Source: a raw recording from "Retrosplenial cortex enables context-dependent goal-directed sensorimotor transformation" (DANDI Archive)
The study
Thirsty head-fixed mice lick for water after a brief whisker deflection, rewarded in only one of two background noises; licking after a tone is always rewarded. The authors ask how context changes cortical activity from sensation to movement.

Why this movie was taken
It is one of many sessions pairing imaging with laser silencing of one cortical site per trial, and was not chosen for what it shows. Awake mouse PB187, left dorsal cortex through the skull; line inferred as VGAT-ChR2 (blue light excites inhibitory neurons). jRGECO1a brightens with population calcium; single cells are not resolved. Grey is dF/F, -3.4% (black) to +10.4% (white), without haemodynamic correction, so blood volume also matters; the laser itself can make a bright light artefact. Anterior right, lateral up, midline at bottom; top right is outside the brain. Pixels 27.8 µm; 0.1 s per frame (5 averaged). Four 5 s trials are joined, jumping at 5, 10 and 15 s. Brown noise (whisker unrewarded). Events, laser 1 s each (x from left, y from top): 1 s no stimulus, control site off left edge; 6 s tone, first lick ~6.6 s, water, laser (27%, 60%); 11 s no stimulus, laser (38%, 31%); 16 s whisker, laser (49%, 60%). No lick response in the others.

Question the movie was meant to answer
Does the cortical signal change around stimulus, laser and licking, where and when, and does it differ between trials?

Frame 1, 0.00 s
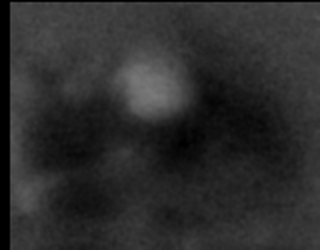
The system is the left dorsal cortex of an awake, thirsty mouse: posterior visual and retrosplenial areas, the somatosensory maps for whiskers, face and limbs, and the frontal motor areas that help plan and drive licking. Whisker input normally reaches barrel cortex through the thalamus within tens of milliseconds and spreads to secondary somatosensory and motor cortex. Here the mouse must also use background noise to judge whether a whisker touch is worth a lick; in this brown noise it is not, while a tone always is. Blue light should excite ChR2-bearing inhibitory neurons, which release GABA and silence nearby pyramidal cells, testing whether each site is needed.

One second before the first event, with no stimulus or laser, the cortex is already unevenly active. A compact lateral, mid-anteroposterior domain has jRGECO1a fluorescence roughly 3% above baseline, while cortex around it, medially, posteriorly and toward the front, sits about 2–3% below. The domain is probably somatosensory, perhaps driven by spontaneous whisker, face or limb movement, or by internally generated activity. The low surround could reflect reduced population firing, but greater blood volume absorbing the light would look the same. This is therefore a fluctuating starting state against which later responses must be judged.

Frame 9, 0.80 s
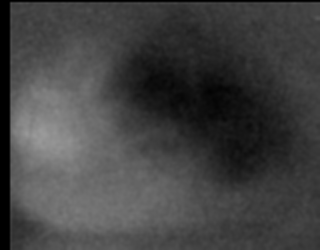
Ongoing cortical activity is moving between areas on its own, still before any stimulus or laser. The lateral, probably somatosensory domain fades unevenly, is nearly gone by 0.5 s, and then falls about 2–3% below baseline. Just medial to it, probable limb or trunk cortex drops below the display floor at 0.3 s and rebounds as a small active patch at 0.5 s.

Between 0.7 and 0.8 s, posterior cortex rises together, to nearly 5% above baseline in probable visual areas and less in the adjoining medial, probably retrosplenial, band. Somatosensory and frontal cortex stay low.

Such reversals within 0.1–0.2 s are too quick for blood volume alone, which weakens that explanation for the fast changes, though not for slower dimming. Synchronised thalamocortical and corticocortical input, perhaps tied to arousal or movement, is a plausible driver. The posterior rise precedes the scheduled 1 s laser, so a later posterior signal cannot automatically be credited to it.

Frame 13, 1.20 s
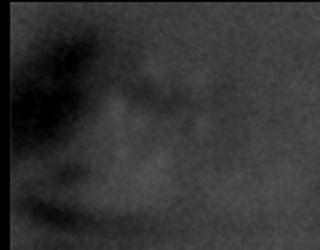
The posterior activation collapses while somatosensory and frontal cortex recover from their trough. Activity first moves forward: by 0.9 s probable visual cortex has dimmed, and the strongest signal, about 4%, lies in medial parietal or limb/trunk cortex. That patch then fades as frontal cortex returns to near baseline, without a clear response there. By 1.2 s visual cortex has fallen from nearly 5% to the display floor, and a narrower medial, probably retrosplenial, band is also low.

The fall starts before the laser, so it begins as the down-phase of a spontaneous wave, with population firing dropping as indicator calcium clears. The deepest part, to about -3%, follows laser onset in the cortex beside the off-field control site, with no bright light artefact visible. In two other control-laser trials of this mouse the same posterolateral cortex also drops from onset, while a tdTomato mouse, probably without ChR2, shows no comparable drop. Stray blue light recruiting inhibitory neurons therefore probably deepened it, so this laser may not be a neutral control for posterior cortex. Blood volume probably does not explain the speed.

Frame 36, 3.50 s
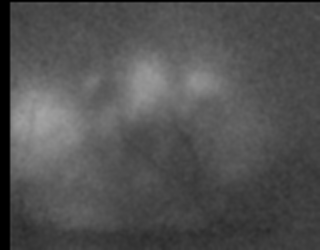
Posterior cortex stays silenced for the laser's full second, then spontaneous alternation resumes and ends in a coordinated visual and somatosensory activation. From 1.2 to 2.1 s the posterolateral signal stays about 1.5 to 3% below baseline and by 2.0 s the trough reaches medial somatosensory cortex, while the posteromedial, probably retrosplenial, band recovers. The posterior trough lifts to near -0.5% by 2.2 s, and parietal-visual cortex reaches about 2% by 2.4 s. Onset and release at the laser's edges, repeated in other control trials of this mouse, favour stray-light inhibition. Visual cortex falls again to the display floor at 3.0-3.1 s with no laser, but that spontaneous dip lasts only about 0.2 s.

During that dip, probable limb/trunk cortex is modestly active. Visual cortex rebounds to about 4% at 3.2 s and 5% by 3.5 s, as two lateral patches, probably anterior barrel and face/mouth or forelimb cortex, reach more than 4%. Frontal cortex rises only weakly. Spontaneous whisking, facial movement or arousal could recruit these maps together; no lick response was recorded. These swings match the size of plausible evoked signals, so single-trial responses will be hard to isolate.

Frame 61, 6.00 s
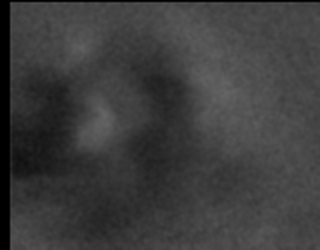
The first trial ends with a sharp, then sustained, sensory-map activation, and the second enters its tone and laser in a spontaneous trough. At 3.6 s the two lateral patches merge at about 6%. By 3.8 s they fade and frontal cortex dips to nearly -2%; at 3.9 s only the front patch, probably face/mouth or forelimb cortex, has returned to about 4%. It weakens again at 4.0 s, then builds to nearly 6% by 4.9 s while visual cortex stays moderately raised. Repeated movement-related input could drive these bouts, but movement is not shown.

The change across 5 s is a trial join, not a shutdown. The new trial is near baseline at 5.2 s; by 5.6 s visual and probable barrel cortex rise about 2%. From 5.9 s posterior cortex starts to fall, and at 6.0 s visual cortex and the front edge of barrel cortex are about 2% below baseline while frontal cortex sits near 1%. A tone response or silencing cannot yet be claimed: onset has only just arrived. A small parietal patch just lateral to the stated laser site stands about 2 points above its surroundings and probably includes the start of blue light brightening jRGECO1a itself.

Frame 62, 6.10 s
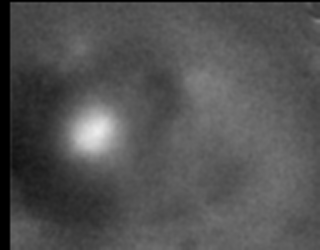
Cortex ahead of the laser site begins to activate just after tone and laser onset, while posterior cortex stays low. Frontal and medial sensorimotor areas rise about 1.5-2% within 0.1 s, reaching 1.5-2.5%, and the trough in probable barrel cortex partly fills. This comes about 0.5 s before the first lick, so sound-driven arousal or early lick preparation could contribute. Scattered laser light is a poor explanation, because a no-stimulus trial of this mouse with a neighbouring posterior laser dims medial sensorimotor cortex instead. Another spontaneous wave remains possible.

At the parietal target, the round spot jumping from about 2% to 9% is probably blue light switching jRGECO1a to a brighter state, a calcium-independent effect known for this indicator (PMC4846379); a tdTomato mouse under the same kind of laser shows no such spot. It hides whether pyramidal cells beneath are silenced.

Visual cortex was already low, so its trough is not evidence of silencing. The posteromedial band beside the site, probably retrosplenial and medial visual cortex, dims slightly further, which could reflect inhibition spreading or continuing spontaneous decline.

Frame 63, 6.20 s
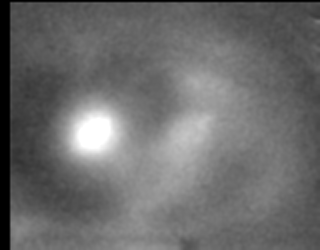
Somatosensory and motor cortex now activate strongly, about 0.2 s after tone onset and 0.4 s before the first lick. An oblique band through probable limb and trunk cortex climbs from about 1-3% to 5-7% within 0.1 s, and a patch lateral and anterior to it, probably face/mouth or forelimb cortex, strengthens to nearly 6%. Most other cortex rises 1-3%, while probable barrel cortex lags between the laser site and the band.

That lag makes scattered light, which should weaken with distance, a poor explanation for the band. Tone-driven arousal, body movement or lick preparation is more likely, and this mouse shows the same limb/trunk surge in rewarded whisker trials without laser. Spontaneous activity reached similar size at 3.6 s.

The target spot now exceeds the display ceiling, probably because blue light has switched more jRGECO1a to its bright state, so local silencing remains hidden. Posteromedial cortex beside it does rise, but only to about 1%, against nearly 3% at the same stage of those unlasered trials. Inhibition spreading from the target could hold it down.

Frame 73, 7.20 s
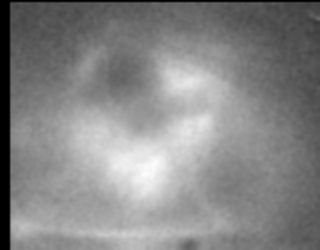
The cortex engages its sensorimotor maps around the first lick, then shows a broad posterior rise once the laser ends. The probable face/mouth or forelimb patch climbs to 9% by 6.5 s, just before the lick at about 6.6 s, so lick preparation or early orofacial movement is plausible. The limb/trunk band reaches nearly 9%, then both weaken slightly by 6.9 s while licking and water feedback could still be driving them.

Posteromedial cortex, probably retrosplenial and medial visual, instead stays near baseline and dips to about -2% at 6.7 s, although it rises 2-4% in this mouse's unlasered hit trials. With the rest of the map so active, this low rim beside the target fits inhibition spreading from it.

From 7.0 s the rim fills, and by 7.2 s the distinct laser spot is gone, its target reads about 7%, posteromedial cortex 5%, and neighbouring medial parietal cortex 9%, above the 5-6% of unlasered hits. Release from GABA explains the refilling; rebound firing, which can last hundreds of milliseconds after photoinhibition (PMC6892606), may add the excess. Reward or licking input could too. Lingering blue-light effects on jRGECO1a could raise the target itself, but not easily the wider posterior rise.

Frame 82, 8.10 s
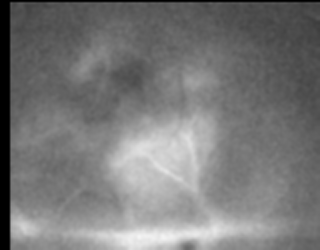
Posterior cortex stays raised after the laser, and activity shifts into limb/trunk sensorimotor cortex while the vasculature changes. Medial parietal cortex eases from about 9% to 7% by 7.5 s but holds there to about 8 s, and visual and posteromedial cortex stay near 4-5% until about 7.9 s. Only the first peak is therefore as brief as a rebound. The former target falls toward 3-4% by 8.1 s. The face/mouth or forelimb patch persists to 7.6 s, then fades. Limb/trunk cortex surges to the display ceiling at 7.8 s, too abruptly for blood alone; it reaches similar levels around licking in this mouse without laser, so licking, reward-related movement or posture could drive it.

The probable sagittal sinus brightens sharply between 7.2 and 7.6 s, and branching vessels that join toward the midline stand out gradually, reaching full contrast by about 8 s. More oxygenated venous blood, which absorbs less red fluorescence, could explain the slow change after the preceding activation. In a tdTomato mouse, however, the sinus brightens within about 0.1 s of a rewarded tone, so brain motion or venous volume probably contributes. A vessel through the front patch darkens, perhaps by dilating. Slower changes from here are partly vascular.

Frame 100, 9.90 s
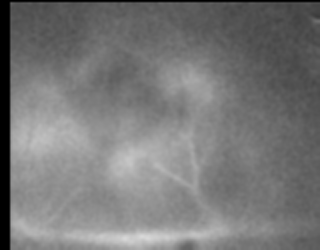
Limb/trunk sensorimotor cortex stays active for over a second more, in bouts, before visual cortex joins in. Its signal dips at 8.7 s, returns to roughly 8-9% at 9.0 s, then contracts to a compact posterior patch, probably hindlimb or trunk cortex, and fades toward 6% by 9.9 s. Renewed firing explains that dip and return better than slow indicator decay; repeated body movement or continued licking could drive it, but neither is shown.

Visual cortex sinks to about 2.5-3% by 9.0 s, then climbs to about 7-8% by 9.4 s and holds to 9.8 s as the face/mouth or forelimb patch restrengthens. Laser had ended over 2 s earlier, so this resembles the spontaneous or arousal-linked recruitment at 3.5 s, not rebound from silencing. Probable barrel cortex and frontal cortex show little comparable rise.

The veins and sinus remain bright throughout, fading only modestly late, which fits a slower vascular response and may lift the surrounding signal.

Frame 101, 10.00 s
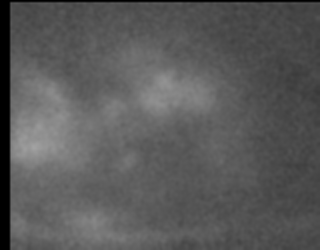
The cortex enters the third trial with its sensory maps already active, a full second before the laser and with no stimulus scheduled. Probable visual cortex sits near 4–5% above baseline. A lateral somatosensory domain, probably face/mouth or forelimb cortex reaching back toward barrel cortex, reads about 3–4%, and a small medial posterior patch, probably retrosplenial, about 2–3%. Frontal cortex stays near baseline. Spontaneous whisking, facial movement or arousal could recruit these maps together, as suggested at 3.5 s.

The loss of the strong hindlimb/trunk signal, now only a faint spot, is the trial join rather than a sudden silencing. The veins and sinus have also lost most of their brightness, which fits a vascular state tied to the preceding licking trial, though a new baseline could contribute.

The lateral domain lies just in front of and medial to the coming laser site, so any later drop there must be judged against activity that was probably transient anyway.

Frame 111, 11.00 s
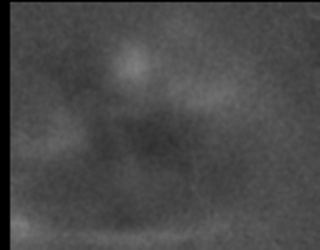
The sensory maps cycle through another spontaneous bout, then activity falls broadly as the laser arrives. Visual cortex fades by 10.3 s while retrosplenial and then medial parietal or trunk cortex briefly rise. By 10.8 s visual cortex partly recovers and two lateral somatosensory foci reach about 4%, plausibly through recurrent thalamocortical drive or facial movement.

At 11.0 s a round spot of about 3% appears in lateral whisker cortex, between barrel cortex and the secondary whisker area; it is probably blue light brightening jRGECO1a. The focus just in front and medial of it dims, while the anterior one weakens less, as local GABA release could produce. Limb/trunk and posteromedial cortex also fall, to about baseline. Limb/trunk and retrosplenial cortex had begun to decline by 10.9 s, so a spontaneous down-phase contributes, but the drop is broader once the laser is on and may include early silencing.

The spot lies about 0.4 mm lateral of the stated site, as the one at 6.1 s did, so the stated coordinates are probably slightly offset.

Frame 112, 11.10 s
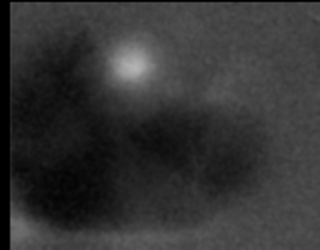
Activity collapses across posterior and medial cortex within 0.1 s of laser onset, with no stimulus scheduled. Probable visual cortex falls from about 1% to about -2%, with posteromedial, medial parietal and limb/trunk cortex similarly low, and the trough extends into a medial patch probably in motor cortex. The face/mouth or forelimb focus weakens to 1% or less, while lateral frontal cortex changes less. The sinus barely dims, arguing against a uniform illumination shift, and the drop is too fast for blood volume alone.

Inhibitory neurons excited at the target, in lateral whisker cortex, could silence local pyramidal cells and remove their drive to connected areas; photoinhibition is known to spread beyond the light itself in this way (PMC6892606). This mouse shows the same abrupt, wide fall when another posterior site is lit without a stimulus, but not when a far-frontal site is lit, so a general reaction to seeing the flash is unlikely. A spontaneous down-phase may still deepen it.

The target spot doubles to about 6%, probably by jRGECO1a photoswitching, which hides the silencing beneath it.

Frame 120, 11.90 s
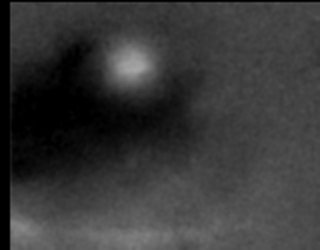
Suppression around the laser target lifts briefly, then returns deeper and holds in posterior and somatosensory cortex until the laser is nearly over. Visual and medial parietal cortex partly recover at 11.2 s. The same dip, partial relief and renewed deepening follow the other posterior laser in this mouse, so the lift probably belongs to the circuit's response, perhaps as inhibitory neurons themselves lose excitatory drive. From 11.3 s cortex medial to the target darkens again, and by 11.6 s visual, parietal and nearby somatosensory cortex reach the display floor.

Posteromedial cortex rises, dips with them at 11.6 s, then recovers to about baseline by 11.9 s. Motor cortex recovers too, while the small face/mouth or forelimb focus fades. The trough bordering the target fits GABA-mediated silencing plus lost drive to connected areas; laser-free dips this deep and broad last only about 0.2 s here. Slow blood-volume changes may deepen the sustained part.

The target spot peaks near 8%, then falls to about 5-6%, in parallel with the tissue around it, as expected if pyramidal calcium also falls beneath a nearly steady blue-light effect.

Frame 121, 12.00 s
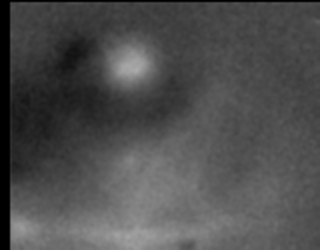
Cortex is released from suppression as the laser ends, posteromedial areas first and tissue nearer the target last. Within 0.1 s, a wedge from the midline through probable retrosplenial, medial parietal and trunk cortex climbs from about 0-2% to 2.5-4%. Visual cortex lifts off the display floor only to between -1 and -2%, and frontal cortex barely changes. The patchiness argues against a uniform light shift, and the speed against blood volume as the main cause.

The laser spot is still present at about 5-6%, but switched jRGECO1a outlasts the light, as at 7.0 s, so its presence does not mean inhibition continues. The medial rise, coming on time for laser offset, is therefore probably release, with a spontaneous wave or movement-related input possibly adding. A dark rim medial and anterior to the target, and a small patch posterior to it, remain below baseline, as if the tissue most strongly inhibited takes longest to recover; visual cortex farther away is as low, so distance alone does not set the order.

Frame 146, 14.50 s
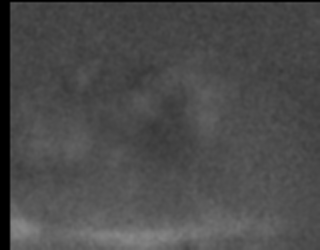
Medial cortex overshoots briefly as silencing ends, and the rest refills and returns to weak spontaneous activity. At 12.1 s probable retrosplenial, medial parietal and trunk cortex reach about 3.5-5%, 1.5-2 points above their level before the laser, and ease from 12.2 s; lateral whisker cortex recovers to about 3% by 12.2 s without clear excess. Rebound firing of released pyramidal cells could do this, though the same medial region rises almost as high at 14.0 s with no laser. The spot has faded by about 12.3 s. A small anterior somatosensory patch, probably face/mouth or forelimb, stays near 2-3% to 13.2 s, while visual cortex dips to about -2% at 13.2 s and recovers by 13.7 s, also without laser.

Fine vessels at the former target stand out from about 12.4 s, strongest at 12.8-13.2 s, and fade by 14.4 s. That local, slow course suggests a vascular response, perhaps to interneuron-released vasoactive signals or to blue light itself, which dilates vessels in naive mice (PMC5290324). The same vessels had also brightened in the licking trial, so local laser is not the only trigger. By 14.5 s most cortex is near 1%.

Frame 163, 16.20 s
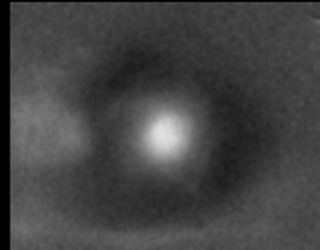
Cortex around the laser target is now silenced in the clearest site-centred pattern so far. The dimming starts in the onset frame, and by 16.2 s a dark annulus surrounds the target in probable limb/trunk cortex. Somatosensory tissue lateral and posterior to it, motor cortex in front and medial cortex all fall from near 1% to about -1 to -2%. ChR2-driven inhibitory neurons releasing GABA, plus lost local excitation, would explain this ring. It appears too fast for blood volume alone. The roughly 9% central spot, probably photoswitched jRGECO1a, and its halo hide the silencing underneath.

Visual cortex, already near 3-5% at 15.9 s, stays around 3%, unlike the posterior collapses in earlier laser trials, so a global down-phase fits poorly.

No whisker response is evident in probable barrel cortex, where part of the ring lies. In two unlasered, rewarded whisker trials of this mouse, barrel cortex rises about 2% within roughly 0.15 s, so silencing may mask a response here. Yet an unrewarded brown-noise whisker trial under the control laser shows less than 1%, so the response may also be weak in this context. Before onset, lateral somatosensory and then visual activity simply continued their spontaneous alternation after the 15 s trial join.

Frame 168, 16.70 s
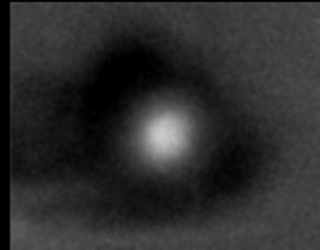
Silencing around the target deepens over half a second, then posterior cortex joins in late. The ring's lateral-posterior part, probably barrel cortex, sinks steadily from about -2% to the display floor, while its anteromedial part nears -3%. Sustained GABA release and lost recurrent excitation would explain this growth; indicator decay and, later, blood volume could add to it. Lateral frontal cortex sinks less, so the suppression is not brain-wide. Still no whisker activation appears in probable barrel cortex, though silencing could hide it.

The medial arc, probably retrosplenial or trunk cortex, is darkest at 16.4-16.5 s and partly recovers, so the ring is not uniformly held. Visual cortex fades from 16.4 s and drops fastest after 16.6 s, from near baseline to about -2%. This delay separates it from the posterior falls at earlier laser onsets. It may be a network effect of silencing that builds up, or a spontaneous down-phase; the trial cannot decide.

The target spot dims from about 9% to 7.5%, but its excess over the surrounding ring stays near 8 points. The target therefore sinks together with the ring, as expected if pyramidal calcium falls beneath a steady blue-light effect on jRGECO1a.

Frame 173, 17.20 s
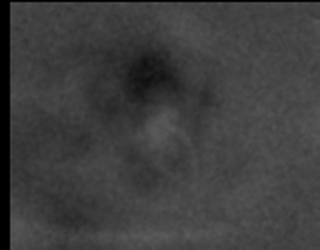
Cortex around the target is released from silencing as the laser ends, and it refills without rebounding. Until 17.0 s the ring holds: probable barrel cortex stays at the display floor and the dimming extends around the target's anterolateral side. Most of the ring then climbs from about -2 to -3% to near -1% by 17.1 s and to about baseline by 17.2 s. Pyramidal cells freed from GABA, regaining mutual excitation, would explain this; the speed means blood volume contributed less to the ring than I suggested at 16.7 s.

A patch just lateral to the target still reads about -2.5%. Its persistence argues against a purely optical ring, and it may mark slower recovery or local blood volume. No delayed whisker response appears there.

The target spot fades over 0.2 s to about 1%, as switched jRGECO1a relaxes, leaving a faintly bright curved vessel beside it. Visual cortex stays 1-2% below baseline through 17.0 s and recovers at 17.1 s together with the ring. That shared release suggests its late fall was at least partly driven by the silencing, although a weak posteromedial dip lingers.

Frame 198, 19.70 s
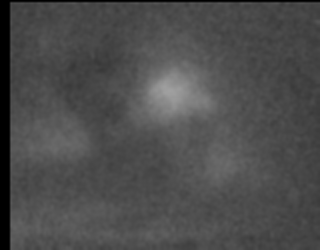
The formerly silenced cortex regains spontaneous activity in alternating bouts, without a single large rebound. By 17.6 s visual cortex reaches about 4%, and an oblique band through anterior somatosensory and probable motor cortex about 3%. At 17.9 s that anterior cortex drops to nearly -3%, and at 18.0 s probable barrel cortex, where the dark patch had lingered, rises to about 2%. GABAergic suppression there was therefore reversible. Two lateral foci then take turns, the front one near 3% at 18.4 s and the rear one about 4% at 18.6 s, as visual cortex peaks just above 4%. The lateral domain reaches nearly 5% at 19.0 s, fades by 19.3 s and climbs past 5% by 19.6-19.7 s. Coming over 3 s after the whisker stimulus, that last bout is probably spontaneous or movement-related, not sensory.

Branching veins near the target brighten by 17.6 s and the sinus by 18.0 s, then both fade by 19.3 s. Oxygenated outflow after interneuron-driven or blue-light dilation fits, as could motion. The same veins stand out comparably in another no-lick recording of this mouse before any local laser there, so neither is required. With no lick response here, my 10.0 s note tied this vascular state too closely to licking.

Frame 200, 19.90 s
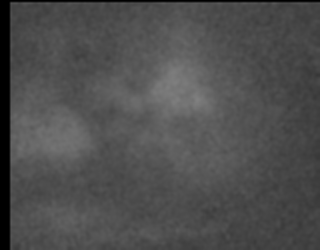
Spontaneous activity disperses from the lateral somatosensory focus into neighbouring maps, closing the movie as it began, with activity shifting between areas. The domain that peaked near 5%, probably face/mouth or forelimb cortex, narrows by 19.8 s and then drops to about 3% by 19.9 s, as if its firing stopped abruptly while indicator calcium cleared. Meanwhile visual cortex climbs from about 2% to 2.5-3%, a weak bridge of about 2% forms through probable barrel cortex, and limb/trunk cortex around the last laser target fills to 1-2%. The small anteromedial focus blurs into this. Corticocortical spread or shared thalamic drive could produce the handover; slow blood volume probably could not.

Tissue silenced at 16-17 s therefore takes part in ordinary activity again. Across the four trials, the ring in the last is the clearest laser effect, but the posterior suppressions at 1.1-2.1 and 11.1-12.0 s also last for the laser and end with it. The sensorimotor surge around licking is the most convincing task-linked change. No whisker response emerged, and one trial per condition cannot separate smaller effects from these swings.

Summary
The dorsal cortex of this awake mouse works as linked sensory and motor maps whose population activity rises and falls together, probably through thalamocortical and corticocortical drive. These maps never rest: without stimulus or laser, visual and somatosensory cortex swing between the display floor and about 5-6% within tenths of a second (0-1 s, 2.2-5 s, 17.6-19.9 s).

In the tone trial, limb/trunk and probable face/mouth or forelimb cortex activate strongly by 6.2 s, before the first lick at about 6.6 s, while posteromedial cortex beside the laser stays low. Medial parietal cortex surges to about 9% at 7.2 s as the laser ends, then limb/trunk cortex reaches the display ceiling at 7.8 s and stays active in bouts to 9.9 s. The sinus brightens from about 7.2 s and branching veins more gradually to about 8 s, from blood changes and probably some motion.

Laser light should drive inhibitory neurons to release GABA and silence pyramidal cells. Cortex around three of the lasers falls at onset, stays low for most of the second and recovers at offset: posteriorly beside the control site (1.1-2.1 s), widely behind and medial to lateral whisker cortex (11.1-12.0 s), and as a ring around limb/trunk cortex (16.0-17.1 s).

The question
Yes for the laser, partly for the task. Bright target spots (6.0-7.1, 11.0-12.2 and 16.0-17.1 s) are probably blue light switching jRGECO1a itself (PMC4846379): they outlast the laser by 0.2-0.3 s, and a tdTomato mouse shows none. The suppression around them is probably neural. It lasts about as long as the laser, whereas comparably deep, broad laser-free dips here last about 0.2 s, and similar suppression recurs in other laser trials of this mouse. Even the control laser lowers posterior cortex, so it is not neutral there.

Sensorimotor cortex rises before and around licking (6.2-6.6 s) and later (7.8-9.9 s), only in the trial with tone, lick and water. Similar limb/trunk surges occur in this mouse's rewarded whisker trials without laser, so the laser is not needed for them; tone, lick and reward cannot be separated. No whisker response is evident at 16.0-16.7 s, though silencing may mask it. Trials differ, but with one per condition and only brown noise, the movie cannot test context.

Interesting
1. The off-field control laser lowers posterolateral cortex for its full second (1.1-2.1 s), while posteromedial cortex recovers. Stray light probably reaches ChR2-bearing inhibitory neurons. Fairly sure of the pattern, moderately of the cause, since a far-frontal laser does not do it. Test: control laser at graded power and distance, no-laser trials, and opsin-negative jRGECO1a mice.

2. Vessels stand out near two former laser targets without a recorded lick (12.4-14 s; 17.2-18.7 s). Interneurons may release vasodilators such as nitric oxide, or blue light may dilate vessels directly, as in naive mice (PMC5290324). Low to moderate confidence: the same vessels also brighten without local laser (8-9 s; another recording of this mouse). Test: reflectance imaging of haemoglobin, opsin-negative mice, and nitric oxide synthase block.

3. Medial cortex overshoots after two lasers: medial parietal to about 9% at 7.2 s, and retrosplenial and trunk by 1.5-2 points at 12.1 s, while the ring at 17.2 s only refills. Rebound firing follows photoinhibition in other work (PMC6892606), but licking adds to the first, and a similar medial rise occurs at 14.0 s without laser. Low confidence, from single trials. Test: the same lasers with and without tone and water, with electrode recordings beneath the target.

